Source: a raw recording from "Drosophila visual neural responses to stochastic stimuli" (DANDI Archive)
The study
The authors alter ion channel expression in single cell types of the fly motion-detection circuit and ask how input timing sets the speed tuning of direction-selective T4 (light edges) and T5 (dark edges) cells. T4 receives excitation from Mi1 and Tm3 and inhibition from Mi4 and CT1.

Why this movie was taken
It is one recording of many, not chosen for what it shows. By its label it is a genetic control: Mi1 driver, no manipulation. The optic lobe of a living female fly is imaged by two-photon microscopy (930 nm), with GCaMP6f in T4 and T5 (brighter when calcium rises). Left: fluorescence, fixed contrast. Right: dF/F against each pixel's 25th percentile in the clip, -59.3% (black) to +779.3% (white), dim pixels damped. The session used visual stimuli including isolated bars; what was shown here, and when, is not stored. 195 frames, 0 to 59.69 s, about 0.31 s apart, from the first 780 of 12762 raw frames, 4 averaged per frame, which blurs fast events; times assume 13 Hz (the series header says 3 Hz). 1 px smoothing. Stored frames appear already motion-corrected, so black margins and jumps can occur; 4 raw frames were moved back. Stripes or uniform background flicker are probably stray stimulus light. No bleaching correction. Scale not recorded; orientation may be rotated or mirrored.

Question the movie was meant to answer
Where and when does calcium-dependent fluorescence in T4 and T5 change, if at all, during the session in this control fly?

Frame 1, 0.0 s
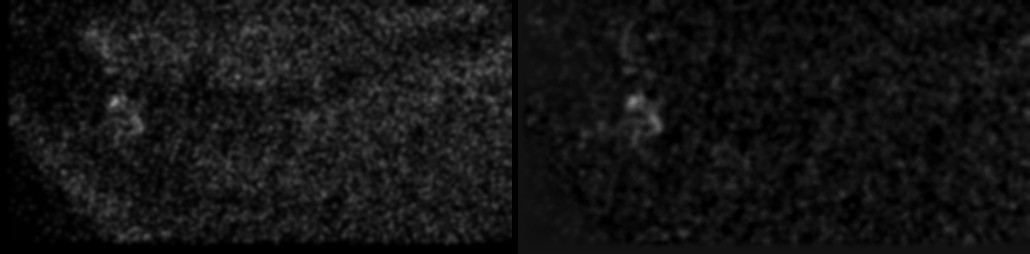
T4 and T5 cells are the first strongly direction-selective neurons in the fly's motion pathway. T4 dendrites in the medulla compare signals from neighbouring points in visual space: fast excitation from Mi1 and Tm3 is offset in time against inhibition from Mi4 and CT1, so a light edge moving the preferred way drives the cell best. T5 does the equivalent for dark edges in the lobula, and both send axons to the four direction-specific layers of the lobula plate. GCaMP6f brightens as calcium enters these cells, lagging and smoothing their voltage. The study alters channels in input neurons to ask whether input timing sets speed tuning; this fly carries the Mi1 driver without the manipulation, so its circuit should respond normally.

At the start most of the labelled neuropil is quiet, with weak, grainy fluorescence close to its own baseline. One small group of processes at the outer end of the neuropil, just inside the gap that separates it from the marginal strip, is the exception: a compact spot and an adjoining curved strand stand several-fold above baseline, so calcium is probably already raised in one or a few neurites. The marginal strip itself is at rest. Whether a local stimulus such as a bar, spontaneous activity or tissue shifting into the focal plane caused this cannot be told from one frame, nor can T4 be separated from T5.

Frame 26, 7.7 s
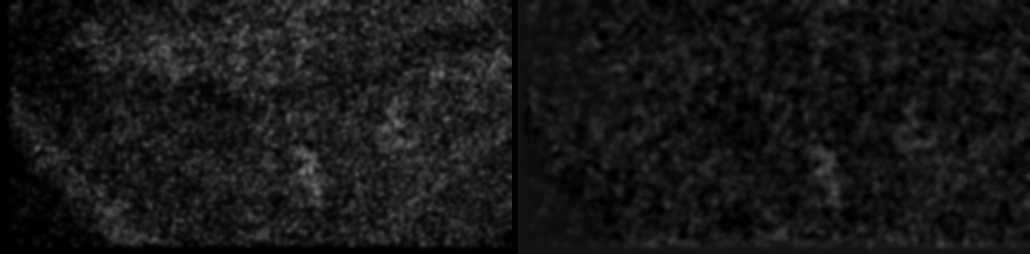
T4 and T5 respond here in brief, scattered bursts. Calcium rises in small groups of processes, falls within about a second, then rises elsewhere while most of the neuropil stays near baseline. The processes active at the start have faded by 0.6 s. Because the tissue outline stays put, this weakens the focal-shift explanation.

Activity is strongest from 1.5 to 2.2 s. A compact far-side patch lights up and its peak moves to the neighbouring processes within that time, while a branched tuft fills in the upper neuropil. At 2.2 s a thin strand drops from the tuft, passes through the deeper neuropil, turns at the lower edge and runs along it toward the margin. This is probably a single T4 or T5 neurite with its terminal arbor, and it suggests that the lower edge is a path for axons; overlapping cells could look the same. All this has faded by 3.1 s. The far-side region is active again at 4.3 to 4.6 s, 6.5 s is nearly silent, and two weak groups are active at 7.7 s.

Small, shifting groups would fit bars reaching different retinotopic columns. The faint light outside the tissue stays flat throughout, so no large change of screen brightness is evident, and spontaneous activity remains possible.

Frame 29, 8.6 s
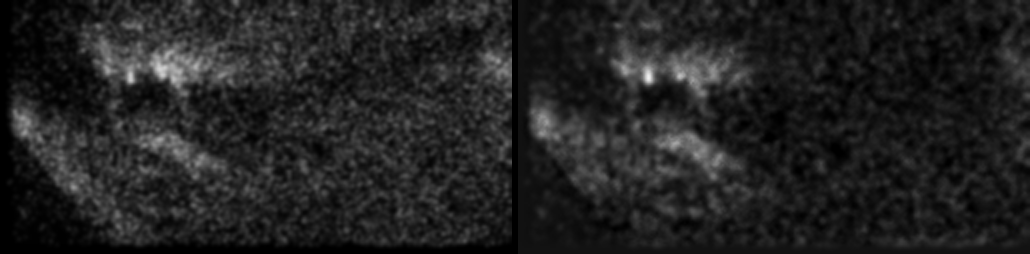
T4 and T5 now show a broader, more coordinated calcium rise than the earlier scattered bursts. By 8.0 s the two groups active at 7.7 s are fading, while a band of processes and a few compact spots brighten on one side of the neuropil, with a faint arch of processes below. By 8.3 s the arch has become a second band, and the tissue margin joins in. At 8.6 s all three are strong, and both bands reach further inward. Faint strands cross the dark gap between the bands, perhaps neurites linking them.

Simultaneous activity in separate bands would fit cells of neighbouring retinotopic columns responding in different layers or compartments, with the inward spread perhaps tracking a moving edge. A wider stimulus or spontaneous activity is also possible. The tissue jumps briefly at 8.3 s, so some change could be focal, but the rise starts before the jump and persists after realignment, favouring calcium.

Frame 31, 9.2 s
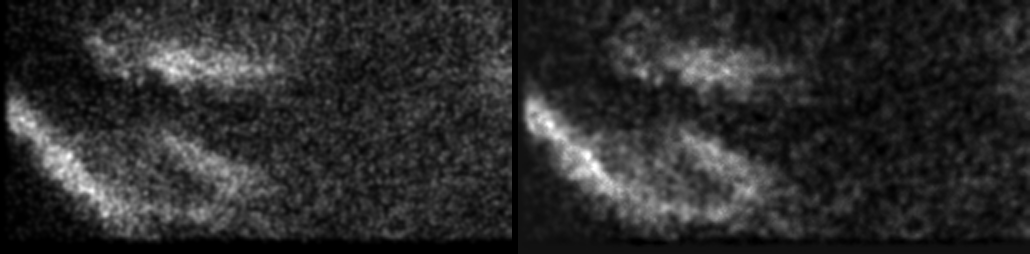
T4 and T5 calcium is still rising, and the active region is moving through the neuropil rather than brightening everywhere at once. Along the tissue margin the rise begins at the outer tip, covers a beaded strip by 8.9 s, and by 9.2 s has strengthened and curved along the lower edge to meet the inner end of the lower band. In the upper band, the compact spots at the outer end fade from 8.6 to 9.2 s while processes further in stay active. The strands across the gap fade too. A small far-side patch, first raised at 8.6 s, stays weakly active.

Activity being lost at one end and gained further along supports the earlier idea of an edge crossing neighbouring retinotopic columns. Light outside the tissue has nearly doubled since 7.7 s. It is probably stray stimulus light, so the screen is probably brightening while the columns are recruited, which favours a visual drive over spontaneous activity. The three bands may be dendritic and axonal layers of these cells, but that is a guess, and staggered responses to a wide stimulus remain possible. A small tissue shift at 9.2 s cannot easily explain the marginal rise, which was already under way at 8.9 s.

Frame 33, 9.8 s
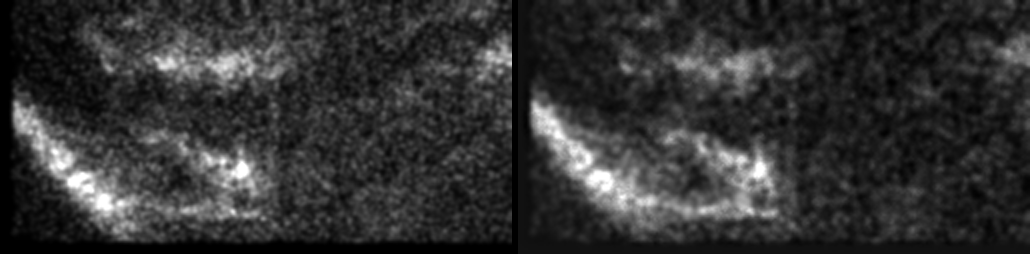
T4 and T5 calcium keeps advancing inward, and it builds most at the front of the active region. In the lower band the inner processes reach half of their rise at about 9.8 s, a second or more after the outer ones, and one compact spot near the inner end is then the brightest part of the band. The processes along the lower edge strengthen toward the same end. The upper band weakens relative to baseline in its outer half while columns further in are still rising. The marginal strip stays strongly active, and its bright beads extend further down.

Column-by-column recruitment in both bands fits an edge crossing matched retinotopic columns. The light outside the tissue is now about twice its starting level, so the screen is probably still brightening as the front moves. The outer tip of the margin remains bright, through slow GCaMP6f decay or sustained input. The spot may be a terminal or a neurite crossing the plane; steadier tissue probably sharpens it. The far-side patch that appeared at 8.6 s brightens from 9.5 s, so activity is not confined to one group of columns.

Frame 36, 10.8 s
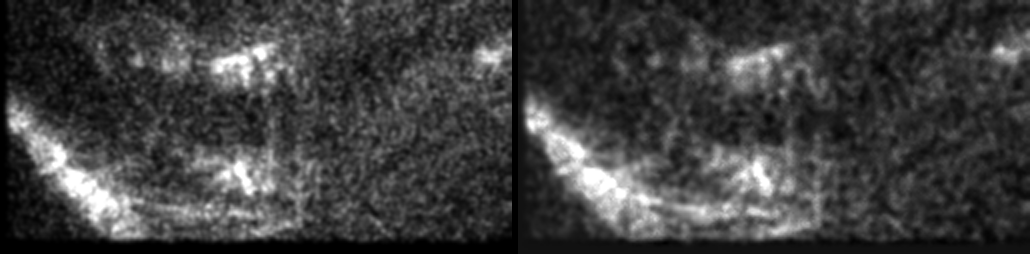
T4 and T5 activity continues its inward shift: calcium falls in the outer processes of both bands while cells further in take over. The outer arc of the lower band fades by 10.2 s, leaving a compact inner cluster. In the upper band the outer half weakens, and by 10.8 s a sharp patch is active at the inner end, about 2.8 s after the outermost columns began. Along the lower edge, active processes now reach beyond their 9.8 s limit and meet a thin upright strand, which turns into a second line beneath the lower-edge strip. It is probably a neurite of a column further in, running from the upper band down and back toward the margin.

Parallel advance in separate bands fits an edge crossing matched retinotopic columns in each layer. The light outside the tissue has roughly tripled since the start, so a light edge or a widening light area on the screen is the likeliest drive, though staggered responses are not excluded. The marginal strip behaves differently: it strengthens until 10.5 s, then its outer tip begins to dim while its lower part stays high, suggesting sustained input or overlapping responses. Tissue shifts blur 10.2 and 10.5 s, so the finer detail at 10.8 s is partly focal.

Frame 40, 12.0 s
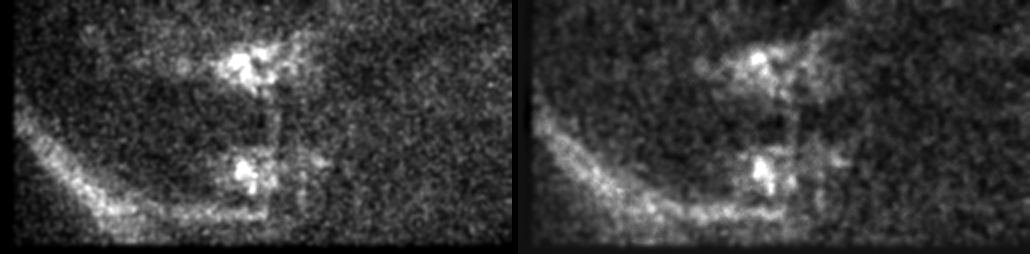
T4 and T5 calcium is now falling along the margin while the inner clusters of both bands stay active, so the response is ending in some processes and not in others. The marginal strip is still strong at 11.1 s. Its outer tip has fallen to half of its peak by 11.7 s, its middle by about 12.0 s, and at 12.0 s the strip is still clearly active, most of all toward its lower end. The far-side patch is mostly lost by 11.4 s.

Fading that starts at the outer tip repeats the order in which the strip became active, as expected if an edge left those retinotopic columns and input ended there first. A drop over roughly a second is plausible for GCaMP6f clearing after input stops. The inner clusters barely move, though processes further inward appear in the upper band by 11.7 s and a small spot in the lower one at 12.0 s, so the front has just passed the inner end. The light outside the tissue is still rising, which makes a continuing visual drive likely; slow or staggered responses fit too. Tissue shifts at 11.4 and 12.0 s soften detail; the stepwise marginal decline is too large and consistent to be focal alone.

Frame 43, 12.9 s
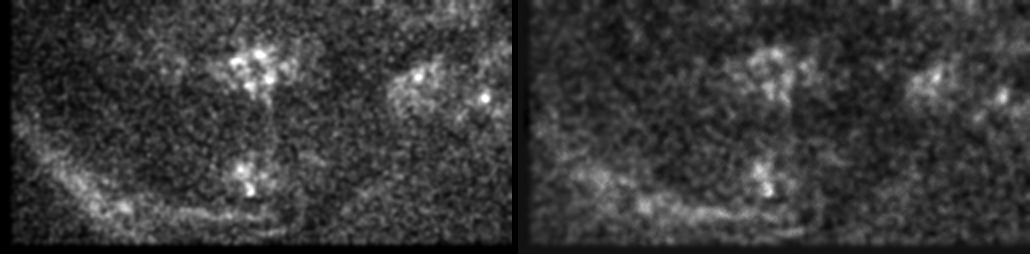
T4 and T5 activity is ending in the columns that have dominated since 8 s and starting abruptly in a separate group on the far side. There, a patch of processes and a compact spot beyond it rise well above baseline between 12.6 and 12.9 s, after only a faint lift in the patch near 11 s. So fast an onset suggests synchronous input to a few cells. The patch lies below the gap that bounds the upper band and well above the depth of the lower band, so it is probably in a different layer from the two bands. A single edge driving one pair of layers from column to column does not explain it; a second moving feature that suits cells of another preferred direction would, and spontaneous activity is possible but less likely while the screen light is still climbing.

Calcium meanwhile keeps falling in the margin, whose outer tip is now near baseline, and in both inner clusters, which stay in place and fade more slowly. The thin strand below the lower edge, probably the neurite first seen at 10.8 s, shows again in the sharper frames at 12.6 and 12.9 s; refocusing may explain its return, but not the large far-side rise.

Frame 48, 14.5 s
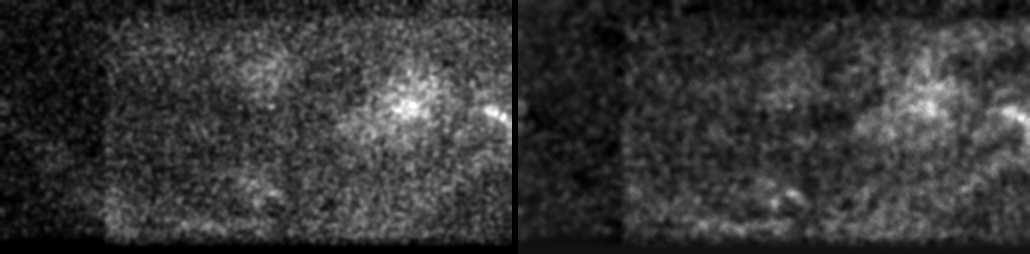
T4 and T5 activity is moving to the far-side columns. There, calcium in the patch that appeared at 12.9 s builds over more than a second into an elongated cluster of processes by 14.2 s. It grows toward the margin side: the first processes reach half of their rise at 12.9 s, those next to them at 13.5 s, and those nearest the older clusters only at 14.2 to 14.5 s. The compact spot beyond the patch stays bright, a short process beside it is active from 13.5 s, and a diagonal strand continuing the curve of the lower edge emerges by 13.8 s and strengthens at 14.2 s.

This spread runs opposite to the inward shift of the two bands, and in a layer between them. Since T4 and T5 axons are sorted into lobula plate layers by preferred direction (PMC6361130), cells of another direction are probably answering a second moving feature. Light outside the tissue has reached a plateau about five times its start, so the screen is probably bright by now. Spontaneous activity cannot be strictly excluded.

Both older inner clusters shrink and the margin keeps fading through 14.2 s, as expected if their input has ended. At 14.5 s a large tissue shift removes the outer margin from view and blurs the rest, so its disappearance and the patch's diffuse look are not calcium changes.

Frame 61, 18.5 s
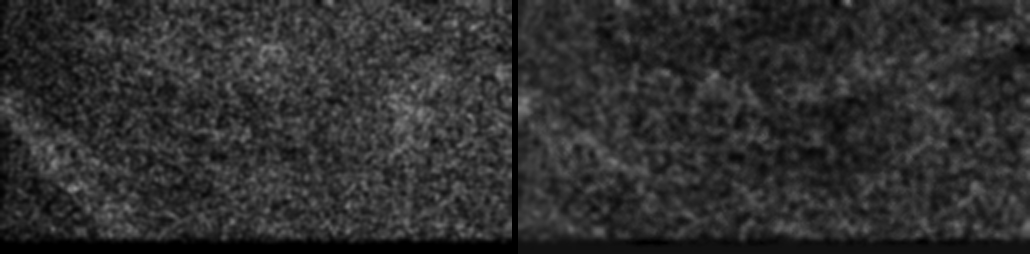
T4 and T5 calcium returns to rest across most of the neuropil, ending the activity that began near 8 s. By 15.1 s the older inner clusters are weak and the far-side compact spot has faded, while the far-side patch stays strongly active and two thin parallel strands, probably neurites, stand out below it. The strands are lost by 15.7 s, when the patch has less than half of its peak signal, and by 16.6 s only a weak remnant of it is left.

Loss of most of the patch signal in about a second fits input stopping and GCaMP6f clearing. Once realigned, the margin is visible again but close to rest, so its disappearance at 14.5 s was displacement.

From 16.6 s the cells are quiet although the whole field, including the space outside the tissue, stays brighter than at the start by the same amount everywhere. This even offset is probably stray light from a bright screen and lifts the grey level of the change signal without any calcium. Quiet cells under steady light are what motion detectors should show: they answered while the light was changing and stopped once it held steady. A slight lift along the margin at 18.5 s is too weak to call a response.

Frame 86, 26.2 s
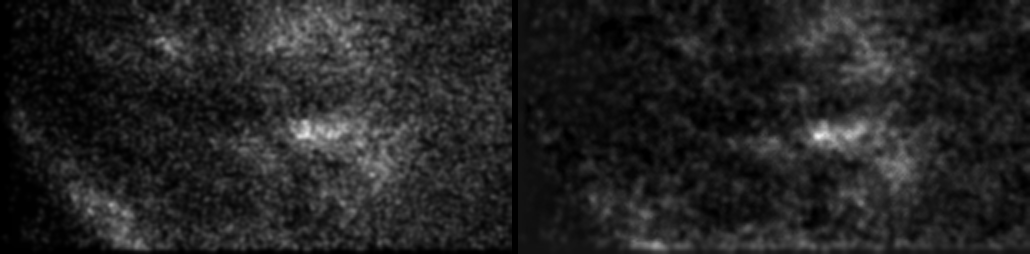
T4 and T5 leave their quiet period gradually, then respond strongly in layers that the first response did not use. From 19.7 to 20.9 s, calcium rises modestly in the outer margin, the upper neuropil, part of the lower band and a far-side group, then mostly subsides by 22.2 s. By 23.7 s an upper cluster and a far-side group are active. From 24.0 to 25.5 s a diagonal row of processes lights up column after column from the far side toward the margin side, crossing about a quarter of the imaged width. It lies in the depth between the two earlier bands. At 25.5 s processes above the level of the upper band join strongly, with upright strands and a patch below the row, and the lower margin rises too. By 26.2 s the row's far half has faded.

Both the direction and the depth are opposed to the response after 8 s. Lobula plate layers hold T4 and T5 axons with different preferred directions (PMC6361130), so an edge moving the other way is the likeliest cause. The light outside the tissue falls from 20.6 s to near its starting level over this period, so the screen is probably darkening, which would suit T5 and a dark edge. Tissue movement alters the shapes and makes the bottom border unreliable, but is smaller than the spacing between layers.

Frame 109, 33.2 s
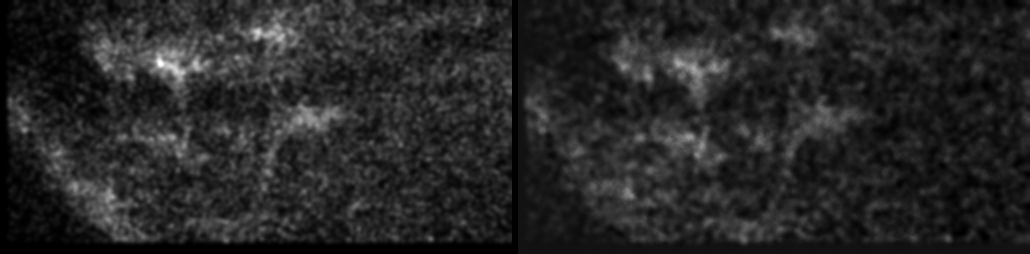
T4 and T5 return to brief, separate bursts, then two different sets of layers become active together. The row active at 26.2 s is almost back to rest by 27.4 s. At 28.6 s, calcium is high in a patch of the same in-between layer, further toward the margin side, with a small spot deeper beside it, and in an upper patch above the level of the upper band. The first pair fades by 29.5 s, while the upper patch outlasts it and is nearly gone by 30.8 s. This continues the travel away from the far side, although the near-silent gap argues against one smooth sweep.

Far-side groups at the same two depths are active at 32.0 to 32.3 s and fade by 33.2 s. In that frame four depths are active at once: near the margin side the upper band and the start of the lower band, and in columns further in a cluster above the upper band's level and a central tuft between the bands. Four depths fit the four axon layers of the lobula plate. Thin strands hang from one upper cluster and curve from the tuft toward the lower edge, probably neurites. The light outside the tissue stays low until about 32 s and is just starting to rise at 33.2 s, so the screen was probably dark during the earlier bursts. Sharper focus helps reveal the strands.

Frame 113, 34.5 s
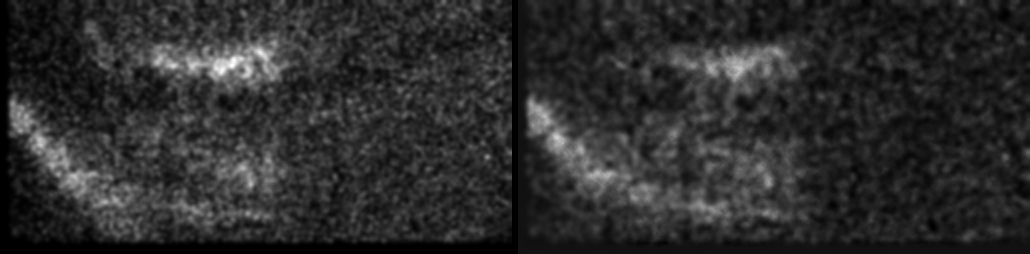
T4 and T5 calcium is again shifting inward through several layers at once. In the upper band, the outer clusters fade after 33.5 s while neighbouring processes further in brighten, so by 34.5 s the strongest signal lies toward the inner end. The margin rises over the same second, first at its outer tip at 33.5 s, then down its length and into a thin strip along the lower edge from 34.2 s. Below the upper band, the outer patch gives way to a diffuse inner one.

This resembles the sequence after 8 s, though weaker relative to baseline and faster: the front covers a similar run of columns in under two seconds. Recurrence of the order in the same layers strengthens the idea of an edge crossing matched retinotopic columns. As after 8 s, light outside the tissue climbs while the front advances, so the drive is probably a brightening on the screen and not spontaneous activity. The central tuft and the innermost upper cluster, which lie at the other two depths, instead fade by 33.8 s, so they belonged to a separate response that is ending as this one starts. Tissue movement blurs 33.8 s and may alter their visibility, but does not easily explain the progressive shift.

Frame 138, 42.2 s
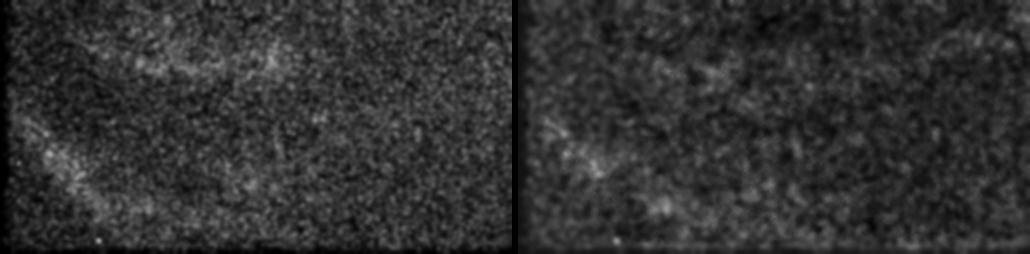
T4 and T5 reach a shared peak across several layers, then return toward rest more slowly than in earlier bursts. At 35.7 s, calcium in the marginal strip is several-fold above baseline along most of its length, and a lower band joins the upper one. By 36.9 s the margin has dropped sharply, though both bands and the strip along the lower edge stay active. Most of the band and margin signal is lost by about 38 s. What remains fades slowly, leaving a few spots at 40.9 s and weak signal, mostly low on the margin, at 42.2 s.

GCaMP6f usually clears within about a second, so this tail probably reflects weak continuing or staggered input. Light outside the tissue rises to its bright plateau by about 37.5 s and holds, which adds an even glow to every pixel, so the true calcium tail is smaller than it looks. The upper band's outer half brightens again at 35.7 s, with a tuft rising above it by 36.3 s, its inner limit stops short of where it reached at 10.8 s, and the far side stays quiet. The edge, if it was one, therefore drove a smaller set of columns this time, or local input followed it. Tissue movement probably softens the last detail at 42.2 s.

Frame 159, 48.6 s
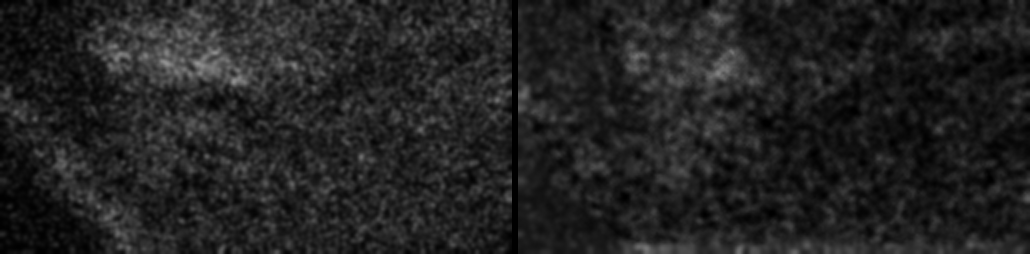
T4 and T5 respond again near the margin side, first in the same layers as before and then in the layer between them. Calcium lingers low on the margin at 42.2 s, then stays near rest through 44.3 s. By 45.5 s, the inner end of the upper band, a patch below it, the strip along the lower edge and the margin are active together. A thin upright strand, probably a neurite, runs between the inner ends of these layers. At 46.5 s only compact inner spots, the lower-edge strip and part of the margin remain raised, and by 47.4 s nearly all has faded.

Inner ends lined up across layers fit cells of matched columns being driven together. At 47.7 to 48.0 s a new patch then lights up nearer the margin side, in the depth between the two bands where the row at 25 s also lay, and by 48.6 s the outer upper neuropil above it brightens diffusely. Light outside the tissue falls from about 45 s, as it did before the response at 25 s, so a darkening screen again probably coincides with a change from one set of layers to the other. The tissue has shifted and blurred at 48.6 s, so the extent of the diffuse rise is uncertain, but the patch precedes that blur.

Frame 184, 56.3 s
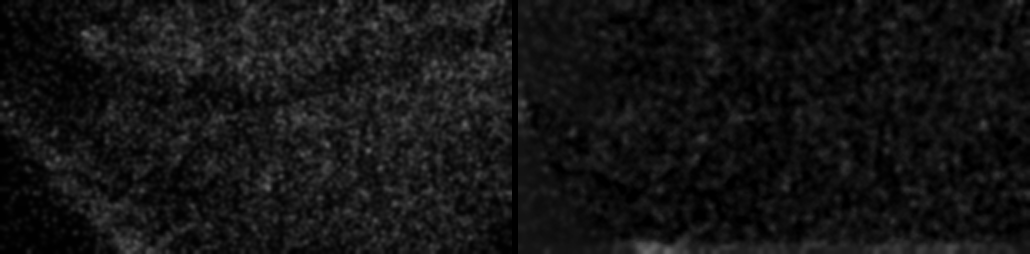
T4 and T5 finish one weak response near the margin side, answer briefly on the far side, then return to rest. The upper neuropil is still raised at 49.8 s, when a narrow strip of processes beneath it is also active, and both have mostly faded by 51.1 s. The strip continues the in-between layer whose patch was active at 48.0 s, and its peak has moved toward the margin by about two seconds later. This is the same direction of travel as in the row at 25 s, and it supports a calcium rise in the diffuse upper signal too.

By 52.3 s, calcium is up in a compact far-side cluster above the level of the upper band and, more weakly, in a row of processes in the in-between layer. Cells of matched columns in this pair of layers were probably driven together. Light outside the tissue has been back at its starting level since about 50.5 s, so this happens under a dark, steady screen, and a small local stimulus or spontaneous activity is likelier than a sweep across the whole field. Only a faint patch and spot remain at 53.8 s.

At 55.1 and 56.3 s the neuropil is near baseline, so these cells again fall silent between responses. The glow along the bottom border follows tissue displacement and is not reliable calcium signal.

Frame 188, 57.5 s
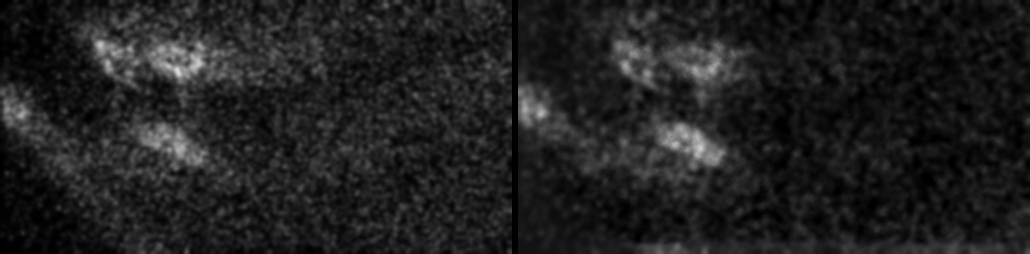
T4 and T5 break their silence with a fast, shared calcium rise across the same three layers near the margin side, while the far side stays quiet. At 56.6 s the inner cluster of the upper band and a patch in the lower band lift weakly. By 56.9 s the outer upper cluster and the margin's outer tip have joined, and at 57.2 s both bands are several-fold above baseline. The outermost processes of the upper band reach their peak at 57.2 s, while those further in are still climbing. A faint upright strand, probably a neurite, then spans the gap below the inner upper cluster.

So rapid a recruitment in separate layers suggests a common drive to matched columns. Although the inner cluster shows the first weak lift, the outer columns peak first, as they did after 8 s and 33 s, which fits an edge entering from the margin side again. Light outside the tissue is only beginning to rise by 57.5 s, so the drive would be at its start; a local stimulus or spontaneous activity remains possible.

By 57.5 s the upper spots soften, while the lower band and margin tip stay strong; slight tissue movement may contribute.

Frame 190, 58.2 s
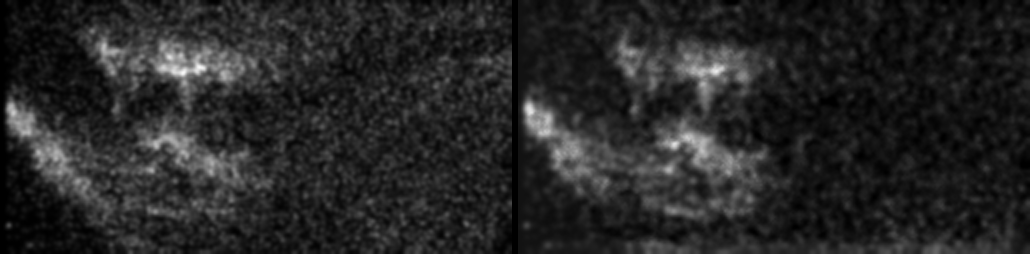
T4 and T5 calcium now spreads from the first-active processes into their neighbours in all three layers, while the far side stays quiet. By 57.8 s the two upper clusters are joined by weaker activity and the inner one strengthens at its inner end. The margin is mainly active at its outer tip until then; by 58.2 s the rise extends well down its length, the lower band reaches further inward, and a strip along the lower edge has joined.

This order, margin tip first and then inward, resembles the responses after 8 s and 33 s, and the light outside the tissue is again rising with it. A recurring edge from the same side is therefore the likeliest drive; staggered responses to a local stimulus still fit.

At 58.2 s a distinct upright strand hangs below the inner upper cluster and a fainter one below the outer, probably neurites leaving the band toward the lower layers. The tissue shifts and sharpens in that frame, so refocusing may exaggerate the strands and the abrupt marginal gain.

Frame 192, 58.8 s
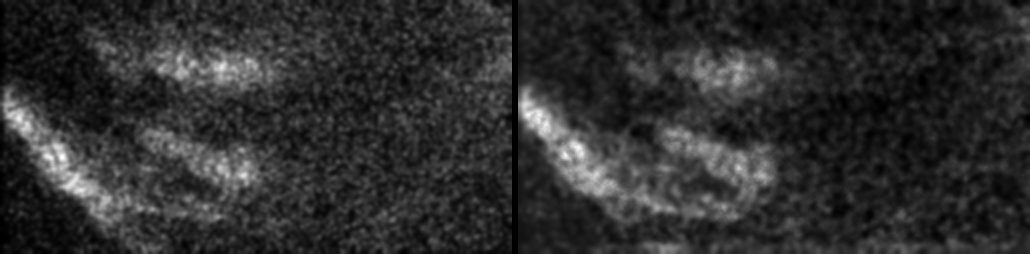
T4 and T5 activity keeps shifting inward through all three layers, dimming in the columns recruited first. In the upper band, the outer cluster is already weak at 58.5 s while processes further in brighten, and by 58.8 s the strongest signal lies toward the inner end. The lower band likewise loses its outer peak, and its inner end becomes brighter. Calcium climbs down the margin and along the lower edge, which by 58.8 s connects with the inner end of the lower band.

This is the third response with this order in these layers, which fits an edge crossing matched retinotopic columns, though staggered local input or spontaneous activity remains possible. The margin's outer tip stays bright, perhaps through slow GCaMP6f decay or sustained input. The marginal gain persists and grows, so refocusing at 58.2 s does not explain it. The upright strands disappear by 58.5 s, as expected if they briefly entered focus, and blur probably softens the bands at 58.8 s.

